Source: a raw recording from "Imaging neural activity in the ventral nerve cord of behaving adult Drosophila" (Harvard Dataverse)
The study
The authors open the dorsal thorax of adult flies to image the nerve cord or neck connective by two-photon microscopy while the tethered fly moves its legs on an air-supported ball.

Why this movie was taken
It is one whole trial of many, collected to assess the functional properties of DNa01, a pair of descending neurons whose axons run from brain to leg neuromeres. The split-GAL4 line SS00731 drives GCaMP6s (cyan, calcium) and tdTomato (red, activity-independent); both together look white. Left: x-z cross-section of the neck connective, about 27 µm wide; vertical is depth, scale unknown. Spots are not individually identified, may include other axons, and the fly's left/right is unrecorded. Right: simultaneous infrared side view; yellow is a computed tint on pixels that moved during that frame, and the panel is black outside 1.5-235.5 s. 325 frames, 0.727 s apart. Behaviour is spontaneous except for air puffs at 121.0, 168.1, 172.5 and 184.4 s. Each frame averages two scans and shows one camera snapshot, so steps and walking direction are not resolved. Tissue motion remains: shifts or changes shared by both colours suggest movement, not calcium. There is no control group.

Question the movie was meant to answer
Does calcium in these axons change over the trial, and how, if at all, does it relate to what the fly is doing?

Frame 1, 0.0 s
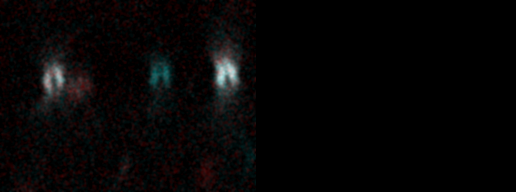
The neck connective is the cable through which the fly's brain commands its body, and this cross-section cuts across a few of its axons. DNa01 neurons, one pair per fly, receive input in the brain and send axons down to the leg neuromeres, where they can influence the circuits that move the legs. When such an axon fires, voltage-gated channels admit calcium, which GCaMP6s reports with a rise in under a second and a slower decay. tdTomato shows how much axon is in the plane regardless of activity. Other work links DNa01 to steering during walking; this trial asks whether calcium follows spontaneous movement and, later, air puffs.

Three axon profiles stand out now. The two outer ones carry both proteins and are plausible candidates for the DNa01 pair, one on each side, though neither is identified. The profile between them shows mainly GCaMP6s with little tdTomato, so it is probably another axon with unequal reporter expression, and motion will be harder to rule out there. All three look doubled with similar spacing, more likely displacement between the averaged scans than paired axons. GCaMP6s is visible, but one frame cannot separate resting fluorescence from recent firing, and the fly's behaviour is not yet shown.

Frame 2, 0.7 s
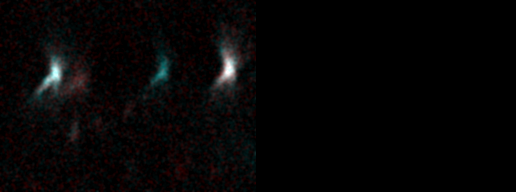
The neck connective is shifting as a unit, and the axons are carried along with it. All three profiles went from doubled to single, each with a similar bend and a tail trailing the same way from its deeper end. Axons do not reshape together in under a second, so this supports the earlier reading that the doubling was displacement between scans. The likely cause is body movement, such as a leg, gut or neck muscle pulling on the cord, but the fly is not yet visible. The brighter cores are shared by GCaMP6s and tdTomato in the outer axons, as expected when two scans overlap better, and need no extra calcium.

The balance between reporters hints at more: GCaMP6s gained relative to tdTomato in one outer axon, the one farther from the middle profile, while the opposite outer axon tipped slightly toward tdTomato. Unequal calcium on the two sides could do this, but so could motion and noise, so one frame does not establish firing.

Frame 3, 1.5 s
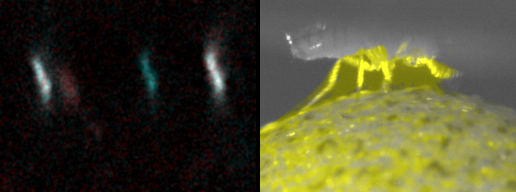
The fly is moving its legs as the side view opens: the motion tint covers several legs and the ball surface beneath them, so they are probably pushing the ball round as in walking. Direction and step pattern cannot be read from this snapshot. Leg and thoracic muscle activity gives a plausible source for the force tugging on the nerve cord, supporting the earlier guess. The connective is still being displaced: all the axons have shifted sideways together, and their bends have straightened into streaks with the same tilt.

The two outer axons now show a similar balance of GCaMP6s and tdTomato, so the side-to-side difference suggested at 0.7 s did not last. A brief calcium difference could have faded, but motion or noise explains it as easily. The middle axon remains mainly GCaMP6s without brightening. Leg movement is therefore under way without a clear calcium rise, though with no rest period yet seen, these levels could already be elevated.

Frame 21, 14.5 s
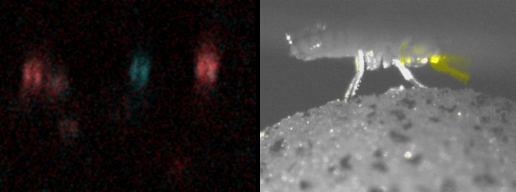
Calcium has fallen in both outer axons as the fly stopped driving the ball. While it moved, levels were high but not steady. The farther axon lost more than half its GCaMP6s signal relative to tdTomato between 4.4 and 8.0 s, though the legs had eased only briefly, near 5.1 s, and were pushing hard again by 6.5 s. The nearer dipped and had recovered by then, so the two sides were already being driven differently. Both were balanced again by 10.2 s. Once the ball slowed at 10.9 s, GCaMP6s fell in both axons together with a time constant near 2 s, leaving mostly tdTomato. tdTomato persists and the middle axon keeps its GCaMP6s, so displacement or loss of focus cannot easily explain the change. Less firing is likely, with calcium being cleared and GCaMP6s decaying slowly.

The ball and supporting legs are now still, while a pair of legs, probably the forelegs, moves off the ball, perhaps grooming. This low level suggests that those at 1.5 s were already elevated. The outer axons therefore seem to follow walking-like movement rather than any leg movement, as expected of DNa01, though one stop cannot show whether they drive it.

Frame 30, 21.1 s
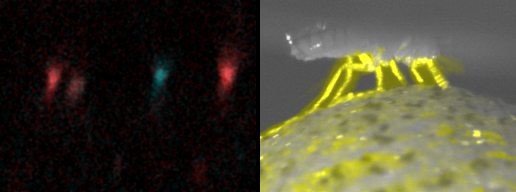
Calcium in the two outer axons stays near its low level while the fly makes one brief burst of leg movement, stops, and starts again. The forelegs come down toward the ball by about 16 s, then several legs push it strongly at 17.4 s. From 18.9 to 20.4 s all visible legs are still, the first clear full rest, and tdTomato dominates both axons even more than at 14.5 s. This supports reading that balance as close to resting calcium.

During the 17.4 s burst, GCaMP6s rises slightly in the outer axon nearer the middle profile but not in its opposite. The hint is gone by 18.9 s, so it may be a brief one-sided response or only noise. A push lasting about a second therefore brings little calcium. Vigorous movement resumes only at 21.1 s, in this very frame, with neither axon yet brighter in GCaMP6s. That cannot show walking without DNa01 calcium, because the indicator has had almost no time to rise. All the axons have shifted sideways together since the foreleg movement ended, probably with the changed posture.

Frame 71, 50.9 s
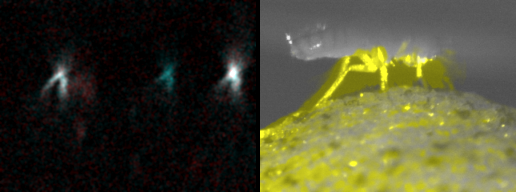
Calcium has risen in both outer axons as vigorous leg movement returned. The rise was under way by 21.8 s, one frame after the legs began pushing, and took about 2-4 s to near its ceiling. So the low level at 21.1 s reflects how recently movement had begun. Through 43.6 s legs and ball move strongly and calcium stays high in both. The dim tdTomato-rich profile beside one axon keeps its balance, so tissue displacement is a poor explanation. The farther axon leans more toward GCaMP6s throughout this plateau, but so steadily that the two probably just hold different reporter ratios; relative to its own range, each is almost equally high.

The fly then rests completely from 45.1 to 46.5 s, and both axons lose calcium. The nearer empties faster, until tdTomato dominates it by 47.3 s, while its opposite keeps much of its GCaMP6s, so the sides may differ in late drive or in decay. Movement restarts at 48.0 s and both have recovered by 50.9 s. This strengthens the link with walking-like movement, without showing which drives which.

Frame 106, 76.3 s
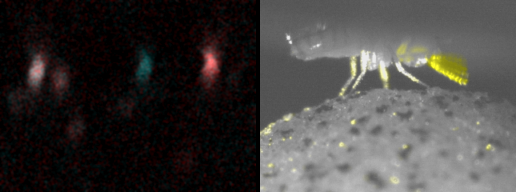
The two outer axons are carrying calcium partly independently of each other while the fly walks. From 57.4 to 58.9 s the nearer axon loses almost half its GCaMP6s signal relative to tdTomato although legs and ball keep moving, while its opposite stays near its ceiling, so at 59.6 s GCaMP6s clearly dominates the farther axon alone. At 69.1 and 72.0 s the bias is weaker and reversed. The middle axon keeps its balance throughout, so shared tissue displacement is a poor explanation, and a difference in decay cannot make one side fall during steady movement and later lead. Unequal drive is likelier. Other work ties such left-right differences in DNa01 to turning toward the more active side (PMC12778575), which cannot be resolved here.

The fly then stops, with legs and ball still from 61.8 to 63.2 s, and calcium falls in both axons. It is low at 64.0 s because movement has only just restarted, and both have recovered by 67.6 s.

By 76.3 s the ball and supporting legs are nearly still, the forelegs move off the ball, probably grooming, and tdTomato dominates again, most in the nearer axon. This repeats the 14.5 s pattern: foreleg movement alone does not hold calcium high.

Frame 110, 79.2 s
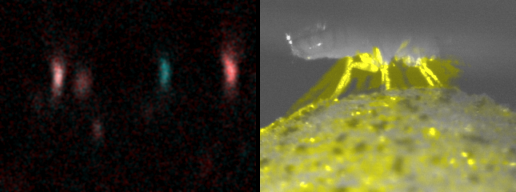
The fly goes from foreleg movement to walking-like movement, and calcium in the two outer axons has barely begun to follow. Through 77.8 s the ball and supporting legs stay still while the forelegs keep moving off the ball, and both axons drift further toward tdTomato, as expected if firing is low and GCaMP6s is still decaying. Most legs and the ball are moving by 78.5 s, yet tdTomato still dominates both axons. By 79.2 s the movement is vigorous and GCaMP6s has turned upward slightly in both. The rise thus starts within about one frame of movement, as at 21.8 s. It does not show whether firing leads or follows movement, since GCaMP6s needs time to rise and frames are 0.73 s apart.

The connective is displaced just as the legs start: profiles split or broaden at 78.5 s, then sharpen in a shared sideways position. This ties the doubling seen at 0 s more firmly to body movement. The middle axon's balance holds throughout.

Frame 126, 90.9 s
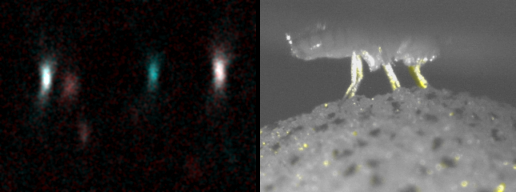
Calcium rises in the two outer axons one after the other as the fly walks, so each probably receives its own changing drive. At 81.4 s GCaMP6s has nearly caught up with tdTomato in the axon nearer the middle profile, while its opposite, after a small rise at 80.0 s, is again mostly tdTomato. By 85.0 s this has reversed: the farther axon is dominated by GCaMP6s and the nearer has slipped back. The nearer is close to balance by 87.2 s, and the middle axon's balance holds throughout, so tissue displacement cannot easily explain the swap. Turning is a plausible cause, given other work on DNa01, but it is not resolved here.

The farther axon is still low almost 3 s after legs and ball began moving, too long for GCaMP6s kinetics alone. Firing itself probably starts late or weakly on one side at this restart.

At 90.9 s legs and ball are almost still, yet calcium remains elevated in both axons. Movement was under way one frame earlier, so slow decay after a very recent stop can account for this.

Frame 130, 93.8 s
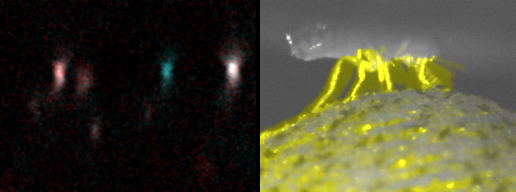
The two outer axons lose their calcium together while the fly rests, then only one regains it as walking-like movement restarts. All visible legs and the ball are still at 91.6 and 92.3 s, and GCaMP6s falls against tdTomato in both axons with a similar time constant, about 2.5 s; the farther reaches the tdTomato-rich state later because it began higher. By 93.0 s tdTomato dominates both. This supports the 90.9 s reading that the lingering signal was decay after a very recent stop.

Movement has begun by 93.0 s with both axons still low. At 93.8 s legs and ball move vigorously, and GCaMP6s has nearly caught up with tdTomato in the nearer axon while the farther stays low. The connective shifts sideways at that moment, but the middle axon keeps its balance, so displacement alone is unlikely to explain a one-sided rise. The nearer axon also led at 81.4 s, so these restarts probably recruit the sides unequally, perhaps with a turn. Firing before or after movement onset cannot be separated at this frame rate.

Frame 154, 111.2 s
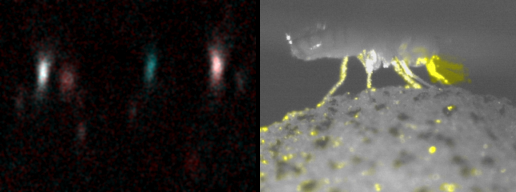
The outer axon nearer the middle profile stays calcium-rich while its opposite remains low through about 4 s of vigorous walking-like movement, from 93.8 to 98.1 s, so the one-sided rise at 93.8 s was more than a brief fluctuation. The fly stops at 99.6 s and is fully still at 100.3 and 101.1 s, with the farther axon rising a little just before. Calcium decays in both, so at 102.5 s tdTomato dominates both axons although the legs are pushing again; they have only just restarted and GCaMP6s is already turning upward. The nearer axon recovers first, at 105.4 s, while the farther stays partly raised, then climbs steeply from 107.6 s. By 108.3 s both are near or above balance. The connective bends at that moment, but the middle axon and the tdTomato-rich neighbour keep their balance, so displacement cannot easily account for the rise.

At 111.2 s the supporting legs and ball are nearly still and the forelegs move off the ball, perhaps grooming. The farther axon still looks the richer, as at 45.8 and 90.9 s, but it peaked higher, at 109.8 s, and has already begun to fall at least as quickly as its opposite. Stronger or later drive on that side before stopping therefore explains this better than slower decay.

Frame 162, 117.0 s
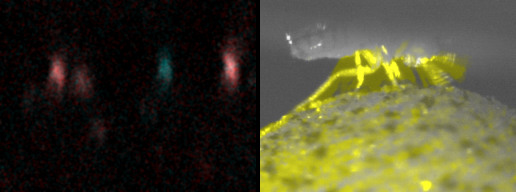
Both outer axons empty of calcium during the clearest rest so far, probably because firing has stopped while calcium is pumped out and GCaMP6s decays. By 111.9 s both have slipped toward tdTomato, and by 113.4 s tdTomato dominates them, with the middle axon unchanged. The farther axon starts higher yet reaches a similar low within about 4 s, and both fall with nearly the same time constant, close to 2 s. This argues against slower decay on that side and favours stronger or later drive before the stop.

At 114.1 and 114.8 s the fly is almost motionless, holding a foreleg raised off the ball. Calcium keeps falling, so holding this posture needs little detectable activity in these axons.

Vigorous leg and ball movement has restarted by 116.3 s, again with both axons low. By 117.0 s GCaMP6s begins to recover about equally in both. The connective shifts sideways then, so this small rise remains tentative. No air puff has yet been given, so this restart is spontaneous.

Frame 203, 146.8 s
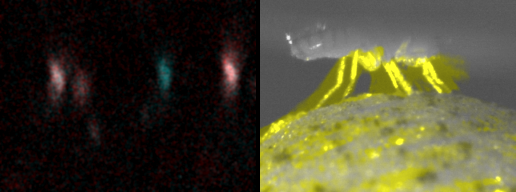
Each outer axon probably receives its own changing drive during this stretch, and the first air puff does not clearly set the pattern. As the fly walks after 117.0 s, calcium climbs to its ceiling in the axon nearer the middle profile by 119.2 s, while its opposite stays low. The fly then stops, and the 121.0 s puff reaches it at rest with the nearer axon's calcium already decaying. Legs stir at 121.4 s and move by 122.1 s, when that axon is still falling. Only from 122.9 s does calcium climb in both, so the puff brings no immediate rise and its effect cannot be separated from renewed walking.

By 127.2 s both axons are GCaMP6s-rich. Movement eases near 131.6 s and the farther axon dips; at 136.6 s it alone has climbed strongly, while its tdTomato-rich neighbour and the middle axon keep their balance, so displacement is a poor explanation; turning remains plausible but unresolved. The connective is displaced between scans at 127.2 and 141.7 s, when both axons remain calcium-rich.

The fly rests again, fully still at 145.4 and 146.1 s, and both axons lose calcium. At 146.8 s both are low although legs and ball are moving, because movement has only just restarted.

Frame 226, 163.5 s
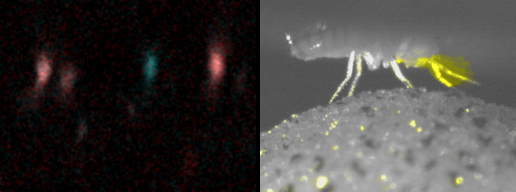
The two outer axons go through a full cycle of calcium loss and return with no air puff, so the fly's own changing motor state probably drives it. After the restart at 146.8 s, the nearer axon fills first, by 148.3 s, and the farther follows. At 149.7 s the ball slows; the farther is balanced while the nearer has already begun to fall. Every visible leg is still from 150.5 s, and by 152.6 s tdTomato dominates both. Legs and ball are moving again at 155.5 s, yet both axons remain low, and the connective splits between scans as in other moments of movement.

By 157.7 s GCaMP6s rises strongly in the farther axon alone, while its opposite stays low for about 4 s of movement, until a partial recovery at 160.6 s. The tdTomato-rich neighbour and the middle axon keep their balance, so displacement is a poor explanation. Because the nearer axon led several earlier restarts, the order of recruitment is not fixed, which fits variable drive, perhaps turning, though that is unresolved.

At 163.5 s the ball is nearly still, the forelegs move off it, and both axons have fallen. The farther axon's rapid drop from a high level further weakens the slow-decay idea.

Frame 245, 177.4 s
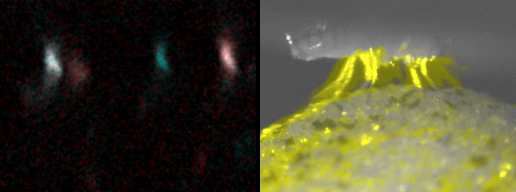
The first puff of this pair, at 168.1 s, probably rouses the fly, and calcium then rises on one side only, as the legs start. Beforehand the supporting legs and ball are still and the forelegs move off the ball, then nearly stop. GCaMP6s falls until tdTomato dominates both axons by 165.7 s, again showing that foreleg movement alone does not hold calcium high. Legs and ball are moving by 169.4 s, about 1 s after the puff. By 170.8 s the nearer axon has more than doubled its GCaMP6s balance, though tdTomato still leads, while its opposite gains only briefly and falls back. Because movement and calcium begin together, a touch response cannot be separated from walking.

That bout lasts barely 2 s. The fly is almost still again when the 172.5 s puff arrives, and restarts at 173.0 s. The nearer axon climbs further at once, to a peak by 173.8 s; the farther follows about 1 s later and is strongly GCaMP6s-rich by 176.6 s, as the nearer slips back. At 177.4 s that difference persists. The connective is thrown far between scans at 176.6 s, but the middle axon and tdTomato-rich neighbour keep their balance, favouring separate, changing drive to each side over displacement.

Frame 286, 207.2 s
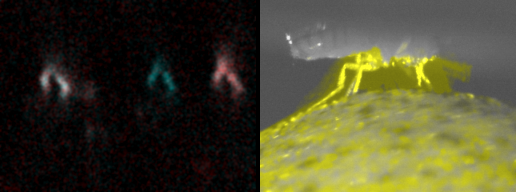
Both outer axons lose their calcium in a full rest, then regain it during sustained leg movement after the last air puff. At 182.4 s every visible leg and the ball are still and tdTomato dominates both, including the farther axon that was strongly GCaMP6s-rich 5 s earlier, which again argues against slow decay there. The 184.4 s puff finds the fly still, and it is moving by 184.7 s. The nearer axon begins to rise at that moment and the farther jumps at 186.1 s, so puff and movement cannot be separated. Calcium then stays high in both through 202.1 s. A single touch response should have decayed by then, so continued firing during movement is likelier.

The sides then part. Movement eases near 202.8 s, and the farther axon falls to about half its earlier balance by 204.3 s while its opposite stays at its ceiling, though legs and ball are moving strongly again. After a short easing at 206.5 s this reverses: at 207.2 s the ball is streaked by fast motion, the nearer has slipped toward tdTomato and the farther has recovered. Calcium therefore does not simply scale with vigour; side-specific drive, perhaps turning, fits better. The connective splits between scans, but the middle axon keeps its balance, so displacement is a poor explanation.

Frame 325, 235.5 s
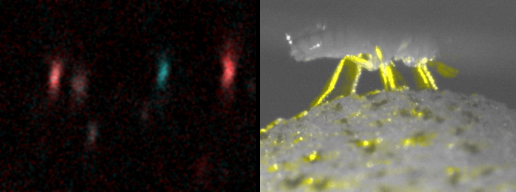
Each outer axon completes its own calcium cycle in the last walking-like bout, with no air puff to prompt it. In the full rest at 212.2 s, tdTomato dominates both. Legs and ball move from 213.7 s. The nearer axon leads, near balance by 216.6 s, and its opposite catches up and slightly passes it at 218.1 s. The nearer then climbs to its ceiling by 221.0 s while the farther slips back.

The sides swap while the fly is still moving: by 223.2 s the farther axon is strongly GCaMP6s-rich and the nearer has fallen, though it recovers partly at 224.6 s. The fly is almost still by 226.1 s and both are decaying, the farther from its higher peak. That peak came during movement, so the farther axon probably fired late in the bout, perhaps with a turn. The middle axon holds its balance, arguing against displacement. Both outer axons are low by 231.1 s, still at rest, the farther settling more slowly.

At 235.5 s legs move and the ball shifts weakly, yet calcium is low. The movement begins only in this last frame, so any response would not yet show. Over the trial, calcium is low in sustained rest and usually rises during walking-like movement, with side-specific timing; cause and direction remain unresolved.

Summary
DNa01 axons carry brain commands to leg circuits. Firing admits calcium, which GCaMP6s reports with a slow decay, while tdTomato reports axon in the plane. Two outer axons, plausibly the DNa01 pair, gain and lose calcium repeatedly. They start calcium-rich, empty by 14.5 s as the fly stops driving the ball, begin to refill at 21.8 s, one frame after it restarts, and stay high through 43.6 s. Later bouts bring separate timing: the farther axon dominates at 59.6, 85.0, 136.6, 157.7 and 223.2 s, the nearer at 93.8-98.1, 119.2, 204.3 and 221.0 s. Both lose calcium in every rest, with time constants mostly near 2-3 s. Foreleg movement off the ball, probably grooming, does not hold calcium high. Each air puff finds the fly still or nearly so, and movement follows within about 1 s, but no distinct puff response is separable. Body movement probably tugs on the connective, since shifts and splitting grow whenever the fly moves.

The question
Largely yes. GCaMP6s relative to tdTomato averages about twice as high during vigorous movement as at rest in both outer axons (1.05 against 0.57, and 0.89 against 0.42), and follows ball movement best after roughly 0.7-1.5 s, a delay slow GCaMP6s could produce alone. tdTomato barely changes and the middle axon does not follow movement, so displacement is a poor explanation. Two other trials of this fly show the same pattern. Low calcium with moving legs at 21.1, 64.0, 146.8 and 235.5 s only marks restarts after a rest. Movement does not fix the level, however: either axon can stay low, or fall, through seconds of walking (farther 93.8-98.1 and 204.3 s; nearer 155.5-158.5 s). Cause, turning and puff effects remain unresolved, and the axons' identity is unconfirmed in this single fly.

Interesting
First, at nearly every restart at least one outer axon begins to rise within about a frame, but the other can lag by seconds (farther at 93.8 and 117.0 s, nearer at 155.5 s). In other work DNa01 firing precedes steering toward its own side, and its membrane hyperpolarises when the fly stops (PMC12279373). The walking state may therefore enable both axons while turning sets their difference. Confidence is moderate; aligning the side difference to ball rotation would test it.

Second, the farther axon looks richer around several stops (45.8, 90.9, 111.2, 226.1 s). Part of this is probably a fixed difference in reporter ratio, since its range is higher throughout. It also peaks late in some bouts, and its decay is slower in some rests but not others, so late drive, perhaps from turning into a stop, remains plausible. Confidence is low; aligning both axons to stops across flies would test it.

Third, the middle axon keeps its GCaMP6s signal through movement and rest. It may be a different neuron with steady activity, but scarce tdTomato makes motion hard to correct. Confidence in a distinct cell type is low; tracing it and measuring motion-corrected GCaMP6s would help.

